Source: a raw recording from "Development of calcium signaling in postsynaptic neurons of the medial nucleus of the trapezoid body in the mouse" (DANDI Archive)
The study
The medial nucleus of the trapezoid body (MNTB) is an auditory brainstem relay of glycinergic neurons, each driven by a giant glutamatergic synapse, the calyx of Held. The authors image calcium in brainstem slices from mice aged one day to three weeks, spanning hearing onset (about day 12), while giving transmitter receptor agonists or trains of electrical stimuli.

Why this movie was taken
It is one of many recordings made to compare receptor-driven calcium signals across ages. Here AMPA, an agonist of AMPA-type glutamate receptors, is applied to a slice from a male mouse at postnatal day 7. Widefield GCaMP fluorescence (brighter when calcium rises). Left: fluorescence at fixed contrast, not bleach-corrected. Right: smoothed dF/F against the first 40 s, with a rough bleaching correction (black -4.8%, dark grey no change, white +14.4%). 100 frames, about 6 s apart, 0 to 594.9 s; every second raw frame, pixels binned 4x4. No motion correction: paired light and dark edges may be tissue movement, slow darkening may be bleaching, bands or uniform shifts may be optical. Drug timing, dose and spatial scale are not recorded. Not chosen for its content; may be uneventful.

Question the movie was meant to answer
Does calcium in MNTB cells change during the AMPA recording at this age, and if so when, in which cells and for how long?

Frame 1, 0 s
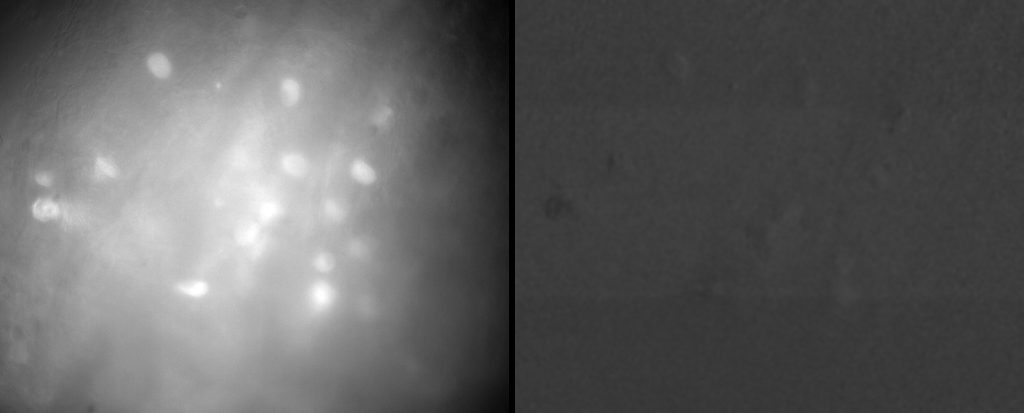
The MNTB principal neurons in this slice appear to be at rest, with no calcium rise yet: dF/F is almost uniformly near zero, as expected for a frame inside its own reference period. Roughly fifteen round or oval GCaMP-bright bodies, probably principal-neuron somata, stand out from a haze that likely combines labelled neuropil and cells below the focal plane. Their unequal brightness cannot be read as unequal calcium, because expression and depth also differ. The brightest tapered cell and the grainy cell at the edge of the group could be strongly expressing, calcium-loaded or damaged by slicing.

In the intact brainstem, each neuron is driven by one calyx of Held, whose glutamate opens AMPA and NMDA receptors; the neuron then sends glycinergic inhibition to other auditory nuclei. At postnatal day 7, before hearing onset, the calyx is large but still maturing, and other work indicates that spontaneous cochlear activity drives it.

Applied AMPA bypasses release from the calyx. It should depolarize the neurons and admit calcium through voltage-gated channels, probably also through AMPA receptors lacking GluA2, with NMDA receptors contributing if glutamate is present. Pumps, exchangers and buffers then restore baseline. The test is which cells respond, and how long clearance takes.

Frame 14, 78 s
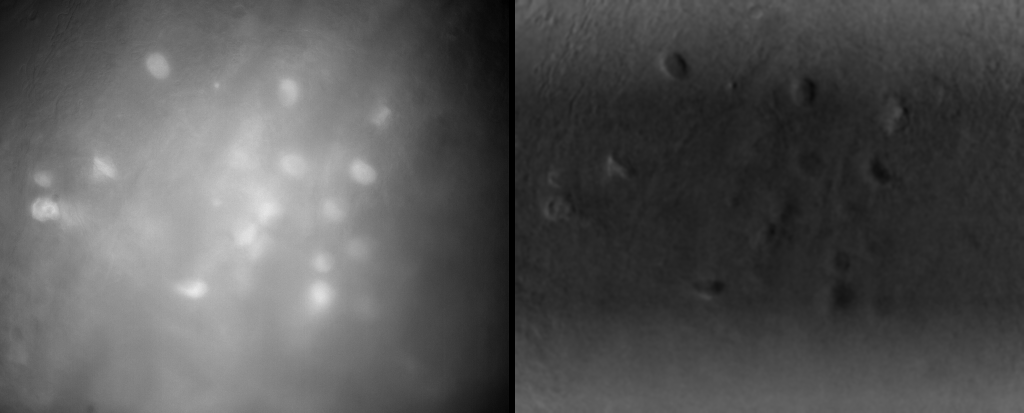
The MNTB neurons show no population calcium rise up to 78 s, but one of them fires a brief calcium transient. A blurred, probably deeper neuron among the central cells brightens between 42 and 48 s, by just under 1% relative to the tissue around it, stays up at 54 s and has nearly returned by 66 s. Its neighbours do not follow, and the slice moves smoothly through these frames, so movement does not explain it. Spontaneous firing or residual synaptic input would fit; one cell does not show that AMPA has arrived.

The slice drifts slowly and steadily, and several somata acquire paired light and dark dF/F edges. The irregular cell near the grainy one, and another at the opposite side of the group, look brighter and sharper and stay so, while the brightest round soma darkens throughout. A small focus change could do both, although bleaching or a modest calcium fall could also dim that soma. The broad bands cross tissue regardless of cells, so they are better read as optical than as neuropil calcium.

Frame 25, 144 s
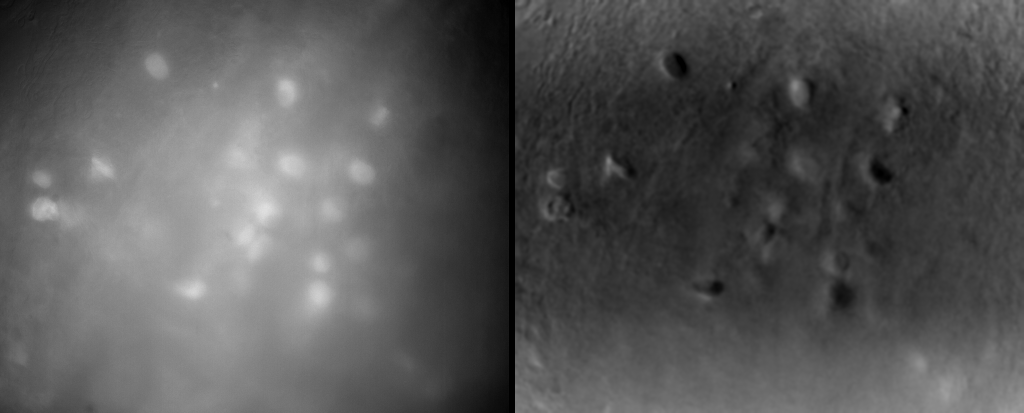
The first population calcium rise begins between 138 and 144 s, in a subset of the MNTB neurons. A soma in the upper middle of the group and the rounded soma below it change from darker than baseline to brighter across most of their bodies. The small soma beside the brightest round one and blurred central cells brighten more weakly. Diffuse patches also appear at the edges of the tissue, away from the main group, where no soma stood out before; these may be deeper cells or neuropil.

Slice drift deepened the paired edges gradually through 138 s, so it poorly explains a sudden, cell-selective gain. AMPA reaching the tissue is the likely cause, with depolarization opening voltage-gated calcium channels and perhaps some entry through GluA2-lacking receptors, but this movie cannot separate those routes.

The brightest round soma and two outlying oval somata show no rise of their own. They may receive drug later, respond weakly, or already be calcium-loaded. Whether the rise lasts is still unknown.

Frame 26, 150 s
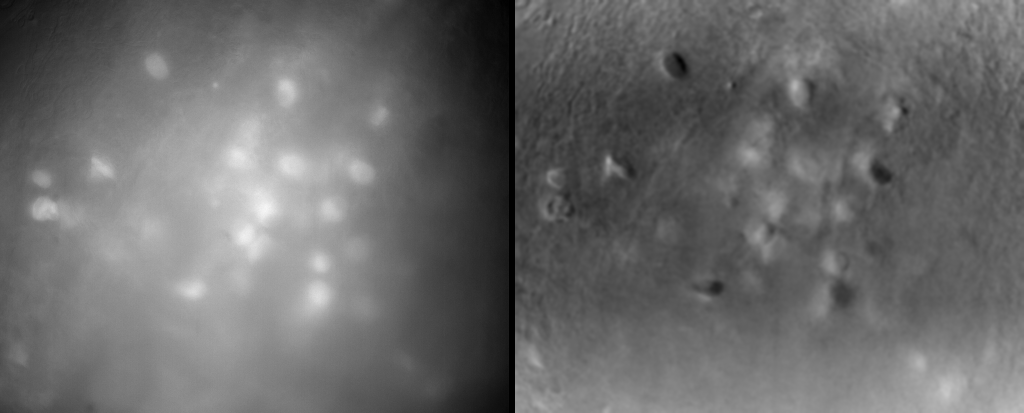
The calcium rise has spread from a few early responders to most of the central MNTB neurons within about 6 s. Blurred, probably deeper neurons on the inner side of the group brighten most, joined by the central cluster, a soma farther across the group and faint cells toward the grainy one. The paired movement edges barely change, so drift cannot explain this.

Such near-synchronous recruitment fits AMPA spreading through the tissue and depolarizing many neurons directly; the staggered onsets probably reflect differences in drug access or in receptor and calcium-channel density. The early upper-middle soma gains little more, perhaps because its rise has slowed. The haze between somata also brightens, through calcium in dendrites and other neuropil, scattered light from deeper cells, or both.

The response is still uneven: the grainy cell, the outlying oval soma nearest it and the tapered cell hardly change. The brightest round soma remains below baseline but lightens slightly, possibly a small rise partly masked by bleaching, defocus or surrounding haze.

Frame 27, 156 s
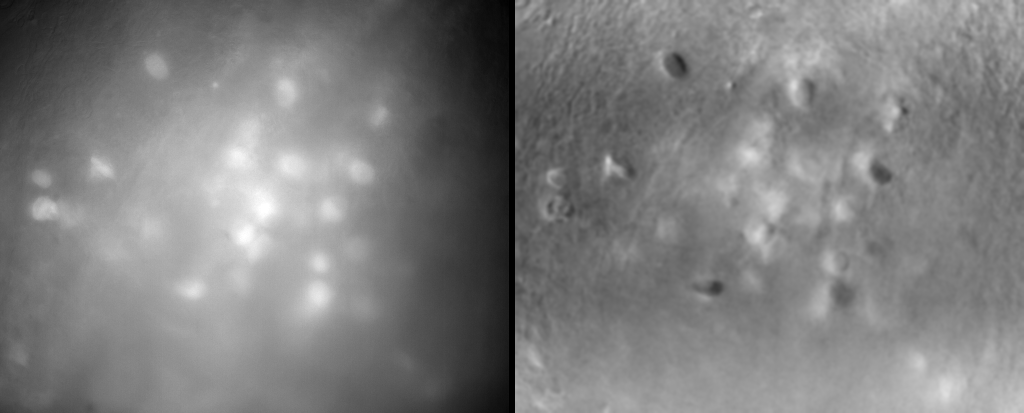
The calcium response is already diverging among the central MNTB neurons: some still climb while the first responders decline, and the haze around all of them rises. The inner-side neurons and part of the central cluster gain a little more, and a faint blurred patch appears between them, probably a deeper neuron joining. The haze brightens broadly across the centre and beyond the upper-middle soma. Calcium entry into AMPA-depolarized dendrites could produce this, but so could light scattered from out-of-focus cells or a modest optical shift, so the haze alone does not establish a neuropil response.

The early upper-middle soma has lost about half of its own gain within 12 s of its rise, while its surroundings brighten. The fall remains when the soma is followed through the drift, so it is not a movement edge: channel inactivation, receptor desensitization or clearance is probably overtaking entry in this cell.

The dark oval soma at the far side of the group lightens only with the haze; the bright patch touching it is a separate, blurred neuron that joined at 150 s. The outlying oval soma on the opposite side and the grainy cell still show no clear response.

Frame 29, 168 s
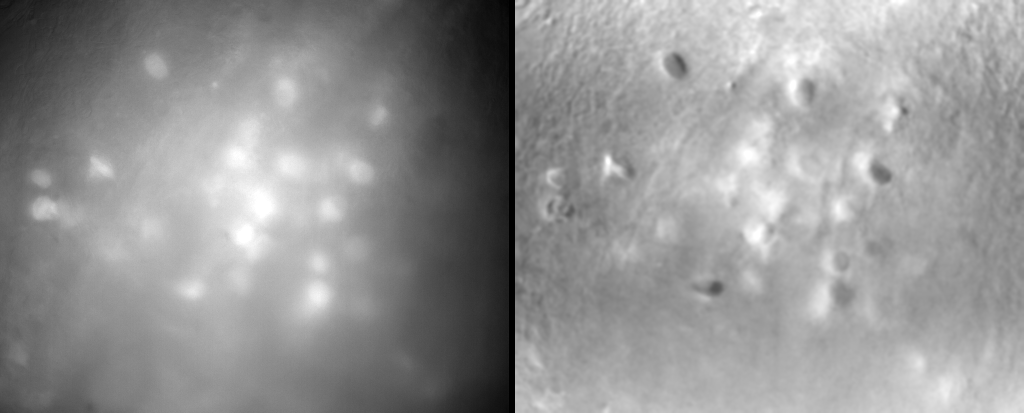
The cell-specific calcium rise has passed its peak in most central MNTB neurons, even though the total signal is still growing. The inner-side neurons stood out most from their surroundings at about 156 s and the neuron farther across the group at about 162 s; by 168 s what they still gain is shared with the haze. Calcium entry is probably near balance with extrusion and buffering, or already falling behind it, although drug presence is not recorded.

The haze brightens across the slice, including areas without visible somata, though less at the tissue edge beyond the brightest round soma. It lags the first neurons and rises smoothly over about half a minute, by 5-8% overall, so it differs from the abrupt single-frame optical shifts. AMPA-activated dendrites and light from deeper cells could produce it; a slower optical change is not excluded.

The earliest cells are recovering first. The upper-middle soma no longer stands out more than before its rise, and the small soma next to the brightest round one has lost about half its gain and turns into a darker disc. These declines remain when the slice movement is allowed for. The outlying oval soma lightens only with its surroundings, so it still shows no response of its own.

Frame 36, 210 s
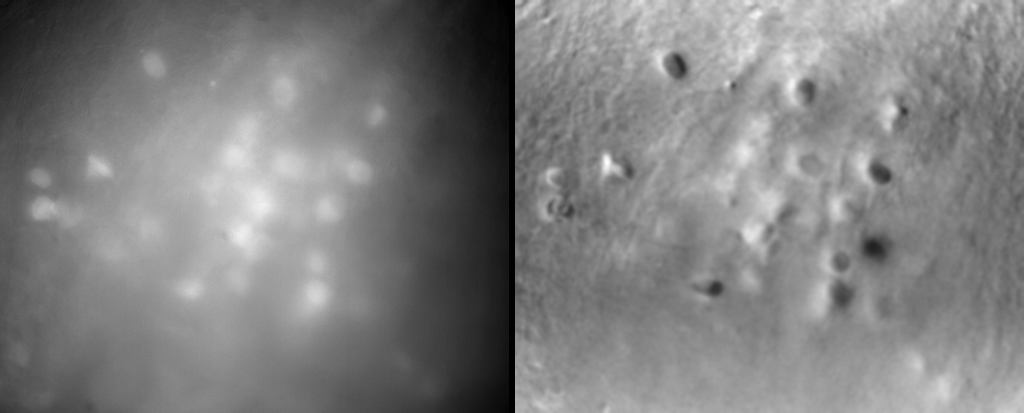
The MNTB neurons' calcium response is waning. Total fluorescence peaks around 168-174 s, but this is mostly the haze, which peaks even where no cells are visible; most neurons had reached their own peak, relative to their surroundings, by about 162 s. The inner-side neurons and central cluster dim from about 180 s, yet still stand above baseline at 210 s. The early upper-middle soma, the rounded soma below it and the small soma beside the brightest round one have lost all the contrast they gained, so their rises lasted roughly half a minute to a minute. Clearance overtaking entry fits, whether through receptor desensitization, calcium-channel inactivation or drug washout; drift and bleaching may exaggerate it.

One blurred soma, beyond the small soma beside the brightest round one, behaves differently. It darkens sharply from about 180 s, loses half its contrast within about 10 s and is indistinguishable from the haze by 210 s. Its drop has no matching bright edge and its neighbours stay put, so drift explains it poorly. The cell may have ruptured and leaked its GCaMP. It had shown no calcium rise of its own, so AMPA overload is not supported by its signal; injury from slicing is at least as likely. Calcium falling from a high resting level is an alternative.

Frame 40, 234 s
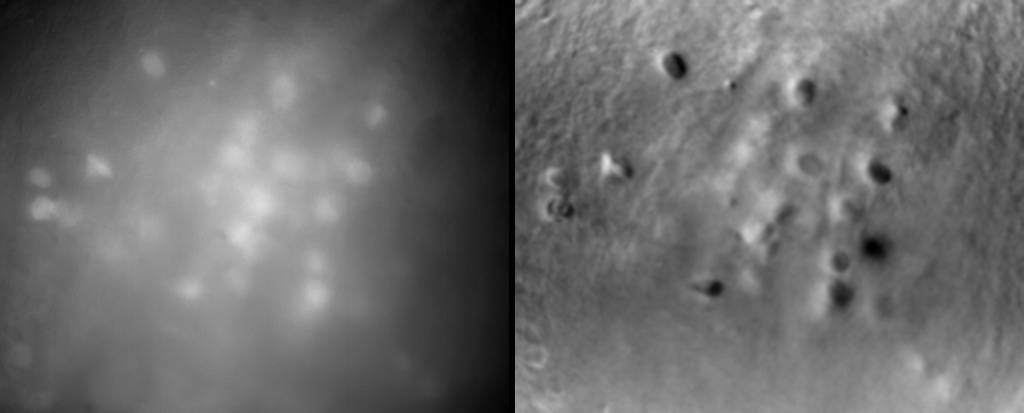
The MNTB neurons continue their slow recovery, with no new responders. The inner-side neurons and central cluster dim from 210 to 234 s yet remain lighter than the tissue around them, so some calcium elevation probably persists about 90 s after the rise began. The surrounding haze falls almost in parallel, most clearly between 216 and 222 s. Part of this decline may therefore be shared neuropil recovery, scattered light from deeper cells, or an optical or bleaching shift, rather than clearance in each soma. A gradual fall would fit pumps and exchangers working against lingering AMPA-driven entry, but without drug timing, slow washout and slow clearance cannot be told apart.

The soma that vanished earlier does not return; its site darkens slightly further, partly with the haze. This persistence makes a brief calcium dip less likely and favours loss of GCaMP from a damaged cell, although a sustained fall from high resting calcium or the cell leaving focus remains possible.

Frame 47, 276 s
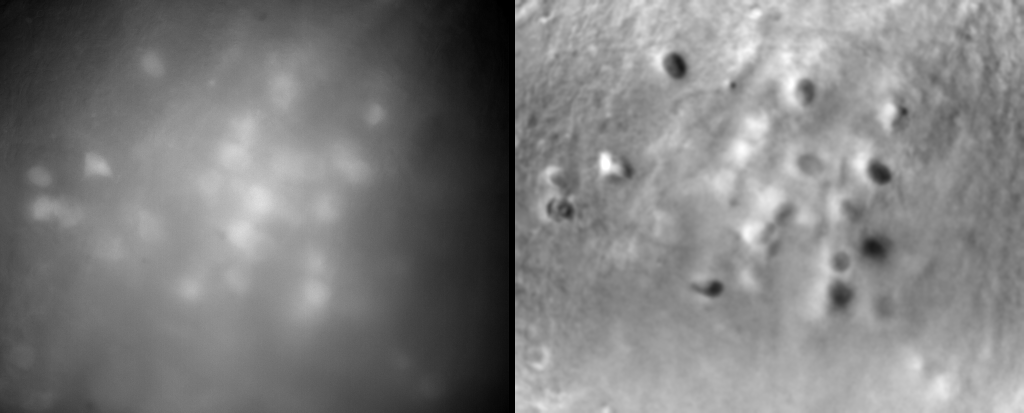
The MNTB neurons' slow recovery pauses, and by 276 s the blurred inner-side neurons and central cluster are brighter again, standing slightly further above the haze. Faint cells between the tapered cell and the grainy one also gain a little. A second calcium rise in deeper neurons, from lingering AMPA or renewed network firing, is possible. The evidence is weak, because the whole slice dims and brightens together at 240-252 s, faster than clearance and re-entry would plausibly alternate everywhere. It then brightens from 264 s even where no cells are visible, so illumination or optics probably dominates.

The sharper somata do not share the gain: the brightest round soma and the upper-middle soma soften, and the soma between the dark far-side oval and the vanished cell turns from partly light to dark. Its calcium may be falling, but focus settling deeper would explain both the losses and the gains in blurred cells.

The vanished soma lightens only with the haze, so it shows no convincing recovery.

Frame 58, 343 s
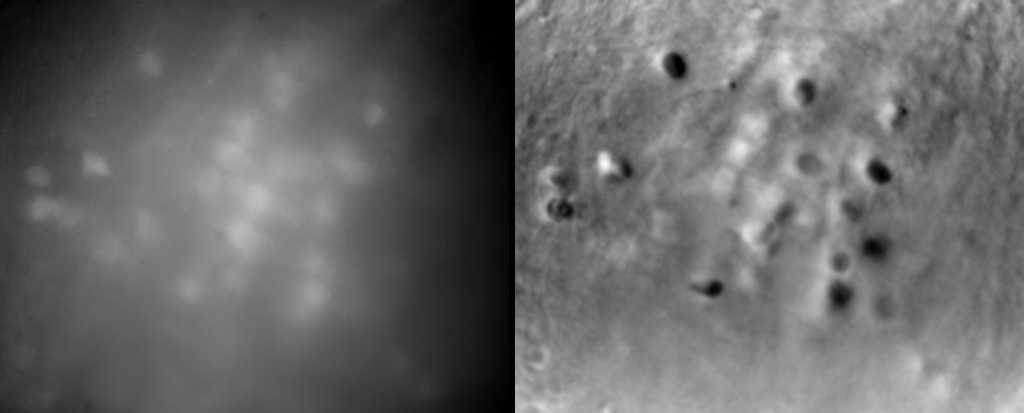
The MNTB neurons resume their slow recovery, and no new cells respond. The blurred inner-side neurons and central cluster fade from about 300 s, yet at 343 s the inner-side pair still stands clearly above the haze, roughly 200 s after its rise began. The central cluster sinks closer to its surroundings. Some calcium may remain elevated in the inner-side cells, where lingering AMPA could sustain entry against extrusion, or clearance may be slow. The focus shift and continuing drift of the slice also contribute, because they bring these deeper cells over tissue that was darker at the start.

The broad brightening that began at 264 s lasts until about 294 s and then falls steadily over the whole slice, so shared optical change, residual bleaching and neuropil recovery blur the true rate of decline. At 288 s the tissue margins dim for a single frame while the centre holds. Dark, nonresponding somata share these slow changes, which weakens the earlier suggestion of a second calcium rise.

The outlying oval soma darkens further, more likely through bleaching and displacement than a fall in calcium. The vanished soma remains absent, still favouring lost GCaMP over a transient dip.

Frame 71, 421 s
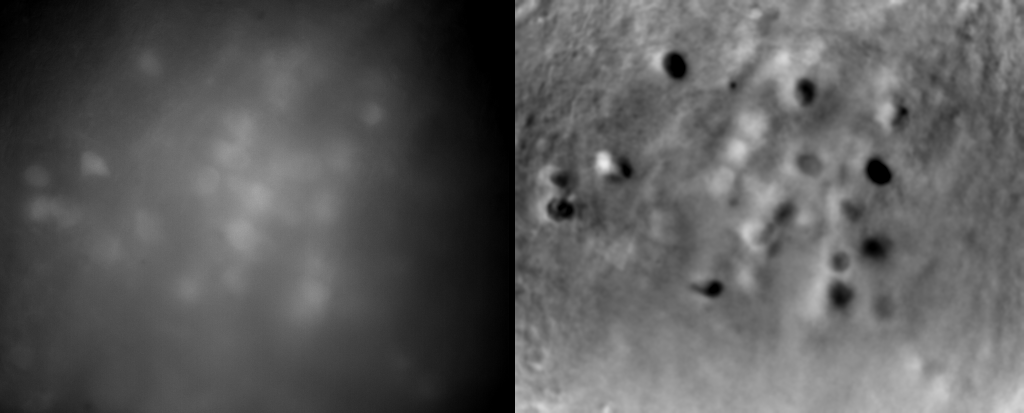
A second MNTB soma probably loses its GCaMP now, while the other neurons change only slowly. The dark oval soma at the far side of the group begins to fade between 348 and 355 s, loses half of its remaining contrast within about 15 s and is almost lost in the haze by 421 s. Every other soma fades gradually over these frames, so neither drift nor a focus change of the whole slice explains so abrupt a loss in one cell. As with the soma that vanished earlier, membrane rupture and indicator leakage would fit. This soma too had shown no calcium rise of its own during the response, so slicing injury or light damage is at least as likely a cause as AMPA-driven overload. A fall from high resting calcium remains possible. The blurred neuron that touches it stays visible.

The blurred inner-side neurons still look brighter than baseline about 280 s after their rise. Followed through the drift, however, the neuron that responded most strongly there stands out from the haze no more than it did before the response, so continued elevation of its calcium is no longer supported. The slice-wide dimming at 367 s, strongest at the margins, has largely reversed by 373 s, so it is optical rather than calcium clearance.

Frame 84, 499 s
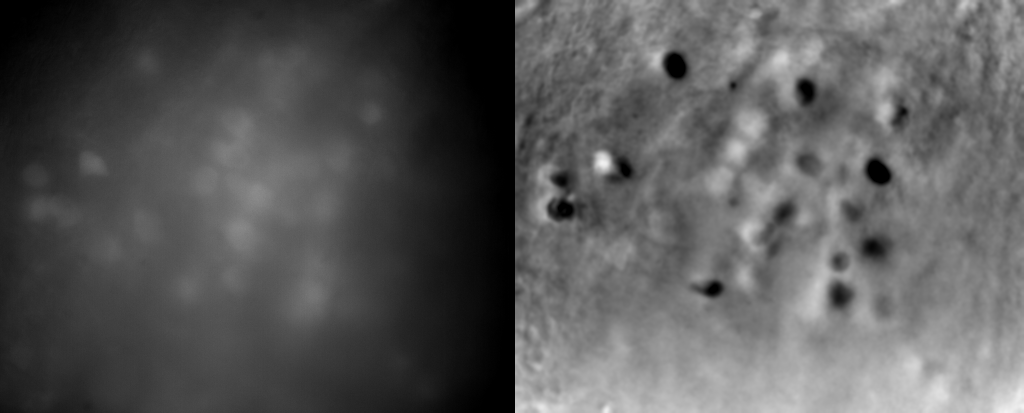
The MNTB neurons show no new calcium rise, and no further soma is lost. The blurred inner-side neurons still look lighter than their surroundings in dF/F about 355 s after their rise. Followed through the drift, the neuron that responded most strongly now stands out less than it did before the response. Its paler neighbour still stands out more, but that cell had sharpened when the focus shifted. Much of the remaining light patch therefore comes from the slice having moved by over a third of a soma width and refocused, and the movie does not establish that calcium stays high for this long.

The raw fluorescence dims across the slice while the bleach-corrected signal holds roughly level, as expected for continued bleaching. The broad dimming at 433 s, strongest at the margins, reverses by the next frame without selecting any cells, so it is probably optical.

Neither soma that faded earlier recovers. That persistence still favours lost GCaMP over a transient calcium fall.

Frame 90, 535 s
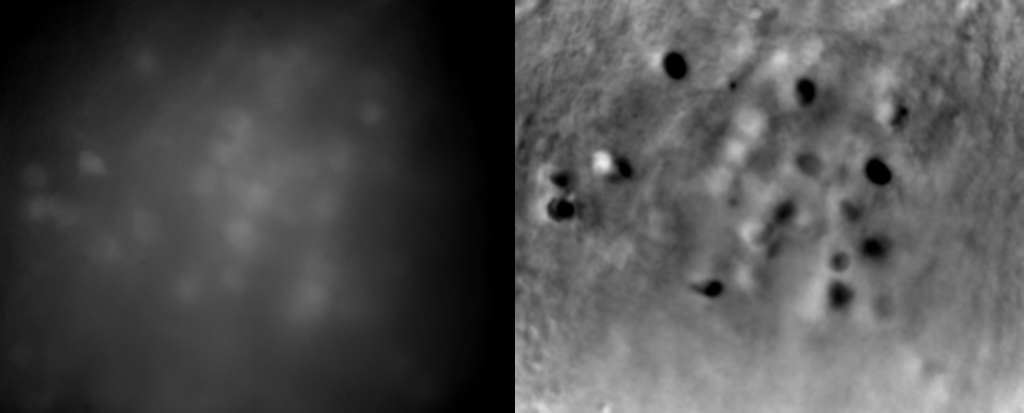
The MNTB neurons show no new calcium event between 499 and 535 s. The blurred inner-side neurons still look lighter than baseline about 390 s after their rise began, and the faintest patch in their chain blends slightly more into its surroundings, by too little to separate from the background shift.

The whole slice dims by 511 s, including regions without somata, and only partly recovers by 535 s. Calcium pumps in separate neurons would not be expected to lower the signal everywhere at once, so illumination, optics or imperfect bleaching correction is more likely.

The two faded somata remain dark, still consistent with lost GCaMP. The other dark somata keep their outlines and lose contrast only gradually, so no further cell appears to be losing its indicator. The remaining light patches come largely from movement and focus: the strongest inner-side responder stands out less from the haze than it did before its rise, so nothing here requires continuing AMPA-driven entry.

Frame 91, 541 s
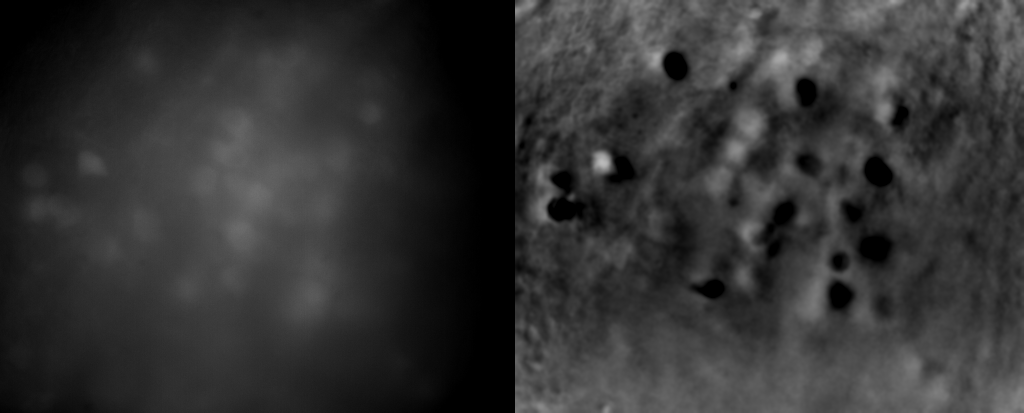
The MNTB neurons show no new calcium event in this 6 s step. The whole slice dims together, including the cell-sparse tissue beyond the group, which loses at least as much signal as the regions full of somata. GCaMP could report a calcium fall within seconds, but AMPA-evoked entry would not be expected to stop in every cell and in unresponsive tissue at once. The two somata that probably lost their indicator darken too, although they should have little calcium signal left to lose. A drop in illumination or another optical shift is the better reading, like the earlier slice-wide dimmings that reversed.

The dark somata look larger and more solid mainly because their dimmer margins now fall below the display's lower limit, so this is not swelling or further GCaMP loss. The blurred inner-side neurons keep their contrast with the haze through the step, so it did not clear calcium from them; their light patches still come largely from movement and focus.

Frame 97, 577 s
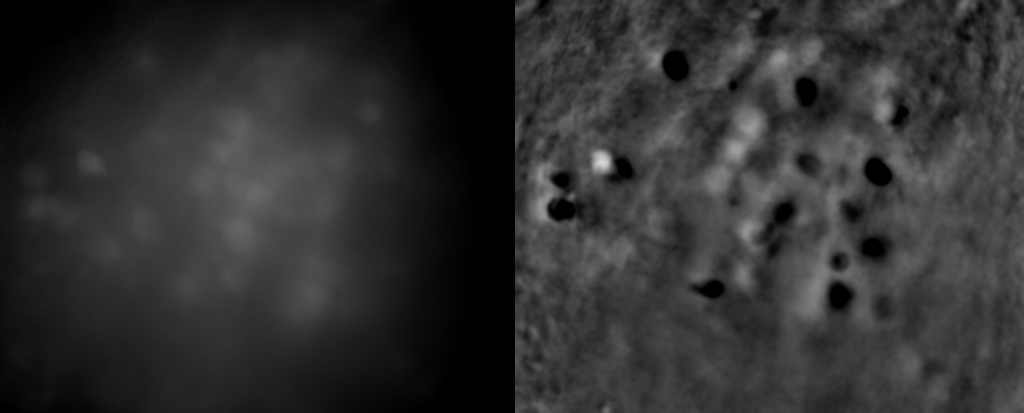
The MNTB neurons show no new calcium event between 541 and 577 s. The slice recovers only partly from its dimming by 565 s, together with the cell-sparse tissue, which supports the earlier optical reading. At 577 s the tissue at the margins, including the cell-sparse area beyond the brightest round soma, darkens within one 6 s step, while the centre of the group holds or lightens slightly. Because that boundary follows no cell outlines and the tissue has few visible neurons, a changed illumination or focus profile is more likely than calcium clearing at the edges or entering central neuropil.

The first soma to vanish now has a smaller dark core, but its margins lighten along with the nearby haze and no cell body reappears in the fluorescence, so indicator recovery is not supported. The other faded soma also stays dark. The blurred inner-side neurons keep their light patches about 430 s after their rise, mostly because the slice has moved and refocused, so the patches are not evidence of lingering AMPA-driven calcium entry.

